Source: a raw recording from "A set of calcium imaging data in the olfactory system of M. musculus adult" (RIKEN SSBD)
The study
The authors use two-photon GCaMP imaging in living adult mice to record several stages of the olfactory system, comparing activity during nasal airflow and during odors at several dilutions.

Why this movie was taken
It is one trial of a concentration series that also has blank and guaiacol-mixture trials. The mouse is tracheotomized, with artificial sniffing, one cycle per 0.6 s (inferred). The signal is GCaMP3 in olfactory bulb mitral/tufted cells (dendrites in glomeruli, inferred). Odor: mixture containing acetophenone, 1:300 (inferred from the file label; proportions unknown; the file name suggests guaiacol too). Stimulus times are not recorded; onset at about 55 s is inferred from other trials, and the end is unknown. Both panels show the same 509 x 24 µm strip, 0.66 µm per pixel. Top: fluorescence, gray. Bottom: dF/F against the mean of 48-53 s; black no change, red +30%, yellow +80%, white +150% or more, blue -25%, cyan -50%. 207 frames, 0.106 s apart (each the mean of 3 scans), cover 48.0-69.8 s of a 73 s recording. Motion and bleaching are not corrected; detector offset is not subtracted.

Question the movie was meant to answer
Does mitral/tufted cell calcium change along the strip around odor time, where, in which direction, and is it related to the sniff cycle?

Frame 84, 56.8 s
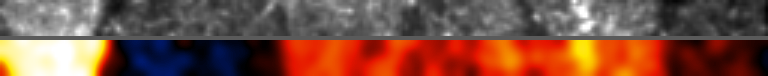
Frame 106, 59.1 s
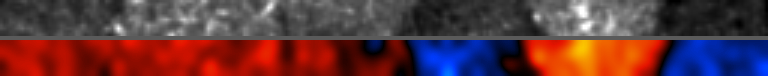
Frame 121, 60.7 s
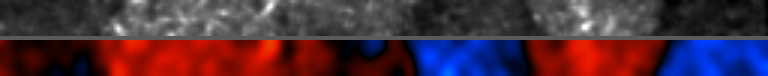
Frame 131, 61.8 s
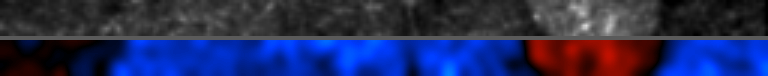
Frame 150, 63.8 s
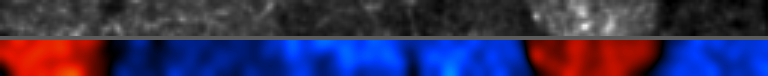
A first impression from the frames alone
One glomerulus is first held down, then recruited more than a sniff late, and stays active about 9 s past the presumed odor end. Frames: it is below baseline at 55.2-55.4 s while its neighbors are strongly excited, joins by 56.0 s, and is still raised in every sheet frame to 69.8 s. Notes: it pulses at +15 to +45% late in the movie. The broad stretch and fourth glomerulus fall together near 61 s, but this one loses only part of its drive. Inference: slow receptor-odor kinetics (late on, late off), facilitating glutamate release, or persistent local excitation by external tufted cells. Late onset with very late offset in one glomerulus fits slow ligand unbinding or mucus retention of one component, but the response still follows each sniff, so it is gated by airflow.

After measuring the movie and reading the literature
One glomerulus keeps odor-like sniff timing after odor
One spot in a mouse's smell-processing brain region joined an odor response about one sniff late and, in 4 of 4 odor trials examined but not in 1 blank, kept pulsing with each sniff near its odor timing after the odor apparently ended.

No odor or airflow trace, receptor-neuron imaging or separate-odor trial exists here, so what drives the late activity is untested. What follows is what is seen, in one mouse and one strip.

Mitral and tufted cell dendrites in these glomeruli pulse gently with every artificial sniff even without odor. In the acetophenone-mixture 1:300 trial, four of six glomeruli brighten at 55.2-55.3 s. The fifth (G5) instead sinks to -15%, then rises at 55.94 s, 0.74 s or about 1.2 sniffs after the earliest. It is above baseline in every frame from 77 to the end. The reader's observation holds, with corrections: the hold-down is small and may be a missed airflow beat; the course dips to 26% near 62.2 s and recovers to about 50%.

Several glomeruli fall together near 61 s across trials, and the blank steps down at 61.3-61.8 s. This supports an odor end near 61 s and a tail of at least 8.5 s.

Sniff phase adds something. G5 peaks 0.24-0.40 cycle later during odor than before it, and 0.30-0.41 cycle later after offset, in 4 of 4 odor trials; 44 of 44 post-odor cycles are shifted, against 0 of 11 in the blank. This looks like continuing odor-type drive, not ordinary airflow drive released from inhibition. The contrast with other glomeruli is thinner. Nine of 10 measurable neighbour tails sit at their own baseline phase, but only 3 had a clearly shifted odor phase to keep: 2 returned and 1, G3 in Acp 1:100, did not. So the behaviour is not exclusive to G5.

Residual odorant or slow receptor deactivation is the plainest source; the tail washes out at guaiacol 1:8100. Against it, the tail regrows in the other 3 odor trials, most clearly in Acp 1:100 (5% to about 40%), which washout alone does not predict. Circuit persistence remains open. One slow-kinetics cause for both late onset and late offset is not supported: onset is about one sniff late in all 4 while the tail varies. A beat expected at 55.3-55.4 s is skipped in 4 of 4, but a clear dip accompanies it only with the acetophenone mixture, so inhibition is a guess.

Averaging, gamma and drift do not explain a glomerulus-specific shift. Long post-odor activity is known, nearest in PMC13066794, also PMC6397951. The phase carry-over was not found in the passages read, and the source paper, which probably plots this series, could not be opened. I rate it a new case of a known phenomenon.

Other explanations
1. Circuit persistence or altered inhibition that moves airflow-driven input to a later phase, no odor left. For: regrowth; long suppression of other glomeruli; late-phase return of G3 in Acp 1:100 too. Against: decay at Gua 1:8100. About 25%; not excluded by any test here.
2. Rebound of ordinary airflow drive. For: G1, G2 and G6 return at baseline phase (G1 to +145%, Acp 1:300). Against for G5: phase shifted in 44 of 44 post cycles. About 4% as sole cause.
3. Odor still on. Against: common fall at 61.0-61.3 s, and steps in the blank. About 5%.
4. Drift, bleaching, focus, display, averaging: below 2%. Averaging three scans (0.106 s) affects all glomeruli alike and cannot shift one; linear, gamma and derivative versions give the same phases. dF/F uses each trial's own baseline, and contrast may be scaled per movie, so absolute levels cannot be compared between trials. The excerpt stops at 69.8 of 73 s, so the tail's end is unseen in 3 of 4 odor trials.
5. Late onset from a slow second mixture component. Against: similar delay in both mixtures and at 1:8100. Masking of the first beat by inhibition is possible: the blank gives +31 to +35% at valve time where Acp 1:300 gives -11 to -15%. But Gua 1:8100 skips the beat with no real dip (-4 to +3%), so inhibition is not shown; subthreshold or late odor arrival in the first sniff also fits.
6. 'Held down' may be a missed airflow beat with calcium decay.

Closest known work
PMC13066794 (opened), nearest: mouse OB glomeruli (Thy1-GCaMP6f), acetophenone among odors, 5 s pulses with PID-checked offset; odor information lasts tens of seconds. Same: long odor-specific aftereffect; ON-excited glomeruli later suppressed, like G3, G4, G6 here in Acp 1:300. Differs: their afterimage is inverted, whereas G5 is excited during and after. Left as new: sniff-phase carry-over after offset, not found in the passages read.
PMC6397951 (opened): some glomeruli stay active after odor and others rise slowly; onset latency is glomerulus-specific, spread about 150 ms. Differs: juxtaglomerular/synapsin GCaMP; no post-odor sniff phase.
PMC6597857 (opened): artificial inhalation at 0.25 Hz, diverse mitral/tufted latencies and durations. No aftereffect in the passages read.
PMC11908152 (opened): concentration-dependent suppression in mitral/tufted glomeruli.
PMC6397952 (abstract only): M/T cells signal concentration steps.
Patterson, Lagier and Carleton, PNAS 2013, 'odor afterimage' (title seen; not found by search): likely the nearest precedent, not read.

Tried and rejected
Free sniff-frequency fit gave 1.652 Hz for Acp 1:100 and a false phase drift; replaced by fixed 1.672 Hz (a check versus 16). Phases of silenced glomeruli discarded as noise. Rejected: my earlier statement that neighbours all recover at baseline phase (G3, Acp 1:100 is an exception; 7 of 10 neighbour cases are uninformative about carry-over). G1's odor phase in Acp 1:300 comes from a near-plateau, decaying response and is weak evidence. Joint dose scaling of delay and tail: rejected. Motion, bleaching, saturation, repeated frames, averaging and gamma: rejected. Not testable here: separate odors, receptor-neuron input, odor concentration, airflow stop, other mice, intermediate dilutions.

